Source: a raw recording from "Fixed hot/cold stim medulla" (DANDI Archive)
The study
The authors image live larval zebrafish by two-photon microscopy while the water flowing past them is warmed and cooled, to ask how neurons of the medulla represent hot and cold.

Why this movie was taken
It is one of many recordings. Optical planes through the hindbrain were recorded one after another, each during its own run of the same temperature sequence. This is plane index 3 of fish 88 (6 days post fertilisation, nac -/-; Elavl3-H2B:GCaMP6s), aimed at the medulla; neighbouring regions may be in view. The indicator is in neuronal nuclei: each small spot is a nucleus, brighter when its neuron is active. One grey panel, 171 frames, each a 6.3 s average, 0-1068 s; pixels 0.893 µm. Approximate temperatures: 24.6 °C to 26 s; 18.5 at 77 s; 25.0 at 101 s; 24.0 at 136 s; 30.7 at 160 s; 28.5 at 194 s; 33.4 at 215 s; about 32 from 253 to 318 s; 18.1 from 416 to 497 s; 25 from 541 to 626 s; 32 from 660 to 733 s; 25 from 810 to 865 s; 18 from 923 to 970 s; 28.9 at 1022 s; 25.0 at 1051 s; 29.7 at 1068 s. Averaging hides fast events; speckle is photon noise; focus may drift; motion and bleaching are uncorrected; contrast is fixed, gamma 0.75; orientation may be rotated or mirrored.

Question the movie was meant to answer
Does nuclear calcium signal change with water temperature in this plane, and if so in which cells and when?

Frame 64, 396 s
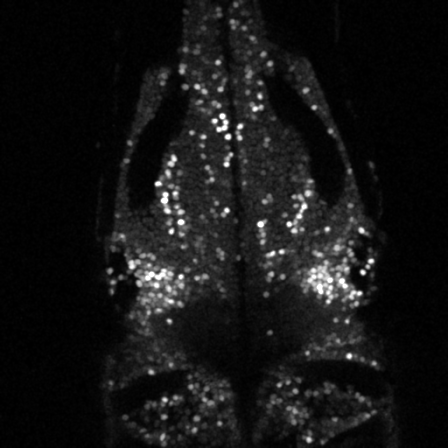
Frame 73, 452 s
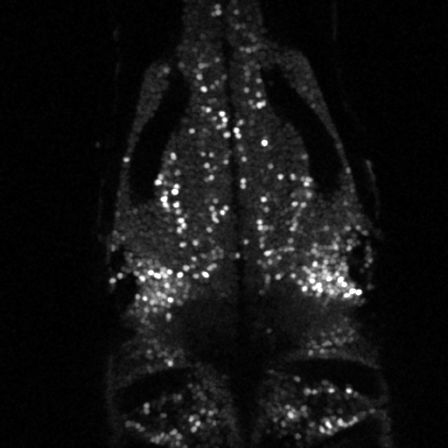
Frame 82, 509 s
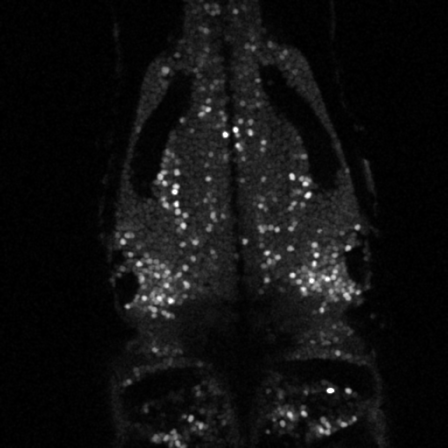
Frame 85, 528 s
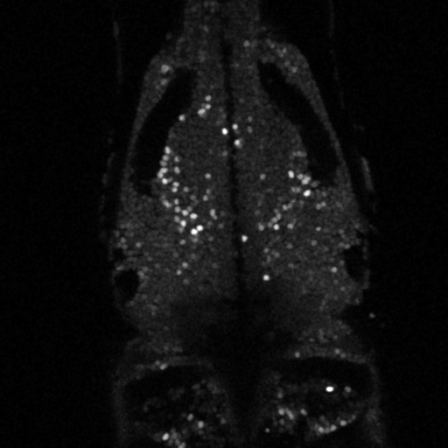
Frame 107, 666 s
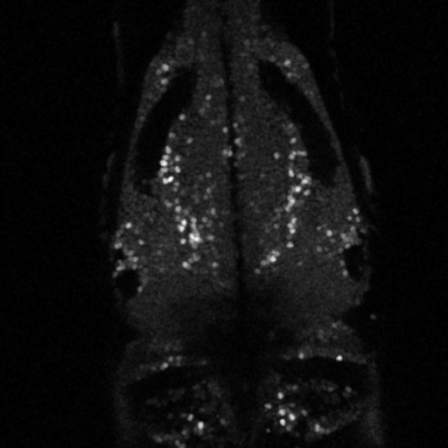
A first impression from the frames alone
Cells in the heat-responsive rostral column end switch on as cold ends, well below the hot range. Seen: a compact cluster is bright at 528 s and 993 s, and the notes record it at 107 s, each time on leaving about 18 °C. It occupies nearly the same place as the cluster that is dense in heat at 220 and 666 s. It is weak at 1068 s during warming without a directly preceding cold period. Inference: cold may inhibit heat-preferring neurons, which then rebound when the inhibition lifts, as in an opponent circuit. Cell identity across cycles is not proven.

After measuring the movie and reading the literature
A few hindbrain cells flare leaving cold
In one imaging plane of a larval fish's hindbrain, the same three neighbouring nuclei brightened each of the three times cold water began to warm, but they lie beside the main heat-responsive cluster, two of them also fire at other times, and why they brighten is untested.

The test this claim most needs, imaging these cells at their own depth through the cold hold, cannot be made from the data: the focal plane moves with temperature and never reached that depth in cold. Inhibition and swimming were not measured either.

What is seen: as water warmed out of about 18 C, three nuclei beside the left lateral column brightened at 3 of 3 exits (frames 18, 84-86, 159-160), reaching 6-10 times local background. Their positions repeat to about a pixel. They were picked by eye; in an unbiased strict test 6 of 725 nuclei pass, including two of these three (B and C), not A.

They are not the heat core. That lies about 9 pixels away and is dim at the second exit; the exit nuclei are about 1.8-3.3 times weaker in heat than on leaving cold. The third exit resembles the heat pattern partly because its ramp reached 28.9 C.

Focus is the chief hazard, so frames were compared at matched depth. Exit means are about two to five times those at 23.5-30.5 C outside exits, from only one to three exit frames per depth. Nucleus A also fades as water cools from 24 to 21 C at nearly steady depth and is dark in cold where it would be visible. Against a pure cold-exit cell, A fires near 24.6 C at the start, A and B reach about 7 near 630 s, and B about 8 while cooling from heat. Nucleus C is the cleanest, but its silence in cold was never observed.

Elsewhere the cluster itself was re-found in 0 of 5 movies. Scattered nuclei passing the strict test exceed chance in 4 of 5 (9, 21, 10 and 5, against 0.3-1.6 expected; the fifth had 1), with 0-4 at warming from 25 C. A simpler count without depth matching gives a clear exit excess only in this movie and plane 1, none in fish 91 (35 vs 33), and the reverse in plane 16 (8 vs 34). Score correlations across exits are no higher than across ordinary warmings. The repeat is moderate.

So the flare is probably real activity, about 0.8; dependence on preceding cold is about even; rebound of heat-preferring cells is unlikely, about 0.1, with no dip below baseline and no clear grading with cold duration. Temperature-band tuning remains open.

The record reports no such class and no paper was found (ten searches). The nearest work opened, an insect review, already describes cold receptors inhibiting warm pathways and OFF signals; only the zebrafish occurrence would be new. Volumetric imaging through cold, with warming across the same band from different starts, would decide.

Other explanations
1. Focus sweep through cells active all along. For: every exit sweeps focus; the cold hold was never imaged at f85-86 or f160 depth. Against: exit means exceed depth-matched frames; A is dark in cold at depths where it is visible. About 0.15 for the group; cannot be excluded for C alone.
2. Calcium left over from cold-active cells at a hidden depth. For: the cold patch decays in the same window; of the loosely scored exit cells, 6 of 11 here and 8 of 8 in plane 17 are cold-preferring. Against: A, B and C rise as the cold patch falls. About 0.1 here.
3. Heat core turning on early. Against: H is 3.4 at f84-85 and about 9 px from A. About 0.05 at exit 2; true for part of exit 3 above about 26 C.
4. Warming rate alone. Against: warming from 25 C, similar or faster, leaves C at 1.7-2.8 in f101-106, below 4 in f24-28 and 1.5-1.9 in f169-171. For: A reaches 6-7 in f25-28 and A and B about 7 in f102. About 0.2.
5. Band tuning (about 21-26 C) whatever the direction. For: A is on near 24 C at the start. Against: A is 1.3-1.6 at 23-25 C after heat (f138-141, arc -31 to -16). Cooling never samples C's depth. About 0.3, untested for C.
6. Swimming or struggling. No tail record. The largest global events (f22, f43) are not exit frames. About 0.15.
These overlap and are not meant to sum to one.

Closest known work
NEAREST OPENED: PMC4843090 (passages read), review of insect thermosensation: cold receptors are inhibited by warming and are suggested to inhibit warm projection neurons through local interneurons; ON, OFF and ON-OFF classes. Same: opponent and OFF logic. Differs: insect first relays. Left as new: only the occurrence, three nuclei in one plane of larval zebrafish hindbrain flaring at each of three cold exits, with scattered similar nuclei elsewhere.
PMC10624821 (passages read): Drosophila projection neurons transiently active at heating or cooling onset. Same: transient responses to change. Differs: the featured cells answer both directions.
PMC9946826 (opened by keyword): cool and warm responses in mouse cortex; the passage returned covered only behavioural training.
PMC13121368 (passages read): larval zebrafish activity mapping with acoustic stimuli; no temperature result in the passages returned.
From memory only, not opened: zebrafish heat imaging reporting hindbrain heat ON/OFF and adapting cells (a lead, not a test).

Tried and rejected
Whole-box mean of the cluster: depth and cold cells mix in. Dark-area fraction as depth gauge: nearly flat (0.25-0.29), replaced by texture PCA. Rise-from-cold count without depth matching: excess clear only in main and plane 1, reversed in plane 16 (8 vs 34). Depth-matched score without a cold requirement: 11, 12, 31, 20, 9 and 8 nuclei at exits vs 0, 0, 2, 2, 0, 0 at warming, but let in cold-preferring leftovers; replaced by a check. Same cells as the heat core: rejected by position. Exact repeats of consecutive frames: none. Could processing make the flare? 6.3 s averaging blends depths during fast drift (f159 especially, so its depth is uncertain) and hides fast events; 0.8 px smoothing partly merges A and B, about 6 px apart; no volume was taken. Clipping at the display maximum (up to about 0.3% of pixels) would lower, not create, peaks. Averaging cannot by itself explain sharp nuclei returning at fixed places, but depth drift remains the main weakness.

